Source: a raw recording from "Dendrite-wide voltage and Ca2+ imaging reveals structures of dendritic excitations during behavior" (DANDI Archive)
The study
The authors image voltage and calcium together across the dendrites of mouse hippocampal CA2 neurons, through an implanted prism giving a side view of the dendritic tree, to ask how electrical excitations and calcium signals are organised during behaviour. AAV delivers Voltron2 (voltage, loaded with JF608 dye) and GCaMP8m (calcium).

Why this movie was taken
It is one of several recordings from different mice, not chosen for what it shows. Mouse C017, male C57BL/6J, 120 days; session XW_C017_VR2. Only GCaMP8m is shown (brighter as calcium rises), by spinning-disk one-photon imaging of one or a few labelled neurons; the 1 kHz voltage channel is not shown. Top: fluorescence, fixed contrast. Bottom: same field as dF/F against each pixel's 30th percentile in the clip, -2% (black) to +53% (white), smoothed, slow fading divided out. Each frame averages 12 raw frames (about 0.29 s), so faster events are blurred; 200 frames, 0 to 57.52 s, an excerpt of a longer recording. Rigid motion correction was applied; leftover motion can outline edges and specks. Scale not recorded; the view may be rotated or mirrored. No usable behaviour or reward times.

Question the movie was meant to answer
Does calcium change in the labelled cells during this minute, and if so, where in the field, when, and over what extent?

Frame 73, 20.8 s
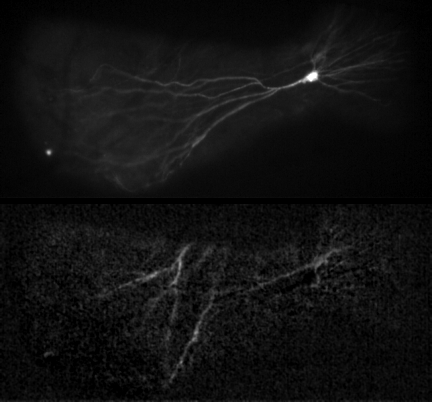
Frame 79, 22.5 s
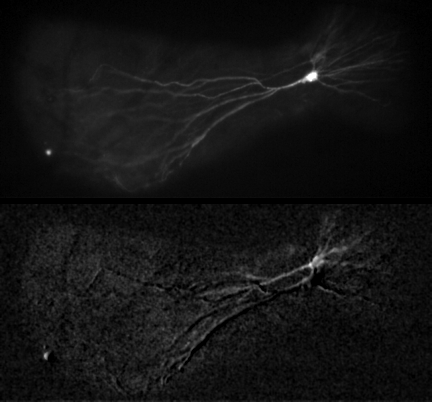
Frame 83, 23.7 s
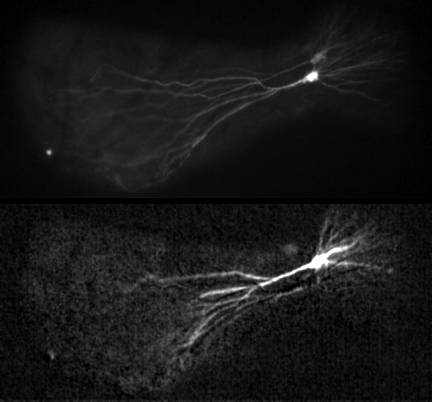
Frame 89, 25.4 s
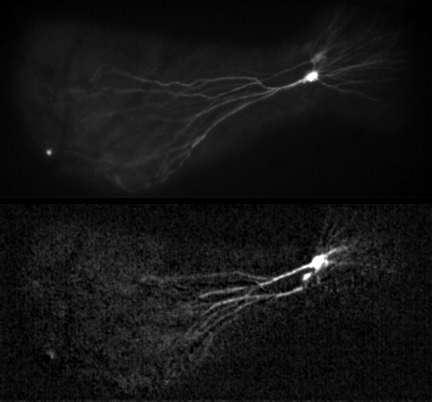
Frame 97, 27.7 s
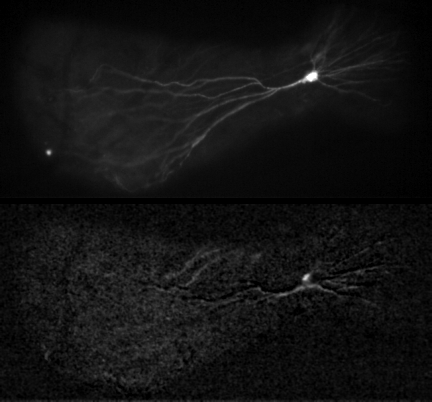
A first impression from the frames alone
An ordered multi-cell sequence appears twice, about 31 to 32 s apart. Seen: steep branches flicker (19.4-22.0 s; 50.9-53.8 s), the tissue shifts, the dim neuron gives a small rise (22.5 s; 54.1 s), then a prolonged whole-tree load (from 23.1 s; from 54.9 s), and the overlapping cell joins (24.0-25.7 s; 56.7 s). Most matching steps are about 31-32 s apart. Such long episodes are absent at other times, when events last one or two frames. Established: hippocampal pyramidal cells can fire at particular places for seconds during running. Inference: the session name suggests virtual reality, so the repeats could be two passes through the same place or task stage, with tissue movement as a crude sign of running. Alternatives are a slow brain-state cycle, arousal, or chance, since only two repeats fit in the clip.

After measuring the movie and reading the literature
Same cell order in two movement bouts
In one mouse, in both of the two episodes of brain movement in a one-minute clip, three sets of hippocampal cell processes showed their main calcium rises in the same order with similar delays, but two episodes and no behaviour record cannot show whether place, elapsed time, arousal or chance set that order.

What is missing comes first: there is no lap position, speed or voltage, and only two movement bouts, the second cut short. A test of place is therefore impossible here.

In 2 of 2 bouts, the main calcium events follow the same order. A speck away from the cell bodies starts to jitter at 18.2 and 50.0 s. Steep processes crossing the field flicker 1.2 and 0.9 s later. A dim pyramidal neuron takes on a strong whole-tree load at 4.9 s both times, and an overlapping cell joins at 5.8 and 6.6 s. Random onsets match this well with p=0.006, and shifts within bouts match the shared lag with p=0.003, but both tests were chosen after the pattern was seen.

Several measurements go against a strict sequence. The overlapping cell also fires briefly at the first movement onset; counting that event puts it first. The steep processes fire again during the second load, and the dim cell fires weakly just before the second bout. Without the dim neuron, the lag match is not significant (p=0.07). The reader's tissue shift comes before, not after, the steep flicker, and the steep processes do not follow the bright cell's tree.

The signals themselves are cellular. The dim soma doubles in raw fluorescence, and motion-only frames lack the events; only the overlapping soma gains up to 13% from motion. Could the processing make this? Averaging to 0.29 s limits the delays but cannot create a second-scale order. One-photon projection merges overlapping cells, so ownership of the steep processes is uncertain. The display ceiling at 53% flattens the loads, so their fine structure is lost. The excerpt, 2,400 of 24,271 raw frames, could make a chance repeat look like a rule; this is the serious risk.

In C018 a main cell precedes a second cell in 2 of 2 fully seen episodes about 25 s apart, but two items agree half the time by chance. The other four movies show no clear repeat. In C009 neuronal signals are nearly absent during jitter, so movement does not drive imaged CA2 cells generally.

I favour movement-linked firing in this field, with place, elapsed time and arousal undecided; that movement means running is inferred. The nearest opened paper, on CA3 dendrites in virtual corridors, already shows lap-tuned activity and global calcium plateaus. What remains is a CA2 example with a repeated order in two bouts. The source paper could not be read. The full recording with treadmill position would settle it.

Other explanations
(1) Time since movement onset, arousal or theta state without spatial tuning, about 40%. For: latencies counted from motion match, neuropil ramps in 2 of 2 bouts. Against: loads end before motion ends in the one complete bout.
(2) Chance order, about 20%. For: two orders of three items agree 1 time in 6, events were chosen after viewing, and counting brief events breaks the order. Against: latency match p=0.006 and lag p=0.003, both post hoc.
(3) Slow brain-state cycle driving both movement and firing, about 10%; two cycles cannot separate it.
(4) Motion or focus artefact, under 3% for the main events. For: the overlapping soma gains up to 13% from motion. Against: motion-only frames lack the events and the dim soma doubles in raw fluorescence.
(5) Fixed rig cycle, about 3%. Against: C018 lag is near 25 s.

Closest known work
Nearest, opened: PMC13475495, CA3 pyramidal soma and dendrite calcium in virtual corridors, with lap-by-lap tuning and global calcium plateaus. Same: seconds-scale whole-tree calcium in a neighbouring area. Left as new: only that it is CA2 and that neighbouring cells repeat an order, in 2 of 2 bouts.
PMC10153397 (opened): CA3 soma, apical and basal dendrites spatially tuned in head-fixed navigation; differs in area and dense populations.
PMC4737730 (opened): rat CA2 place cells, less stable than CA1 or CA3; electrophysiology, no dendrites.
PMC6428725 (opened): CA1 oriens interneuron dendrites show spreading calcium in running; relevant only if the steep processes belong to an interneuron, which is untested.
PMC8185092 (not opened, abstract): place cell sequences coordinated by theta in active behaviour.

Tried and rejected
Motion artefact as source of the main events: rejected. Steep branches as part of the bright cell: not supported by event maps; the bright soma itself is saturated in 69% of sampled top-panel values and was not scored. Fixed cycle shared by mice: lags differ. Shift after the branches: rejected, jitter begins first on the independent speck. My own earlier point that the lower somata F and G fire only in quiet is withdrawn as evidence: four events after the clip start, all in quiet, p=0.10; the clip start, where F and E also fire, contains jitter (frames 5-11) and is not clearly quiet. 'Other events last one or two frames' is slightly low: up to 1.2 s. Not possible here: full recording, lap position, voltage. A check failed on a library argument and was replaced by a check.

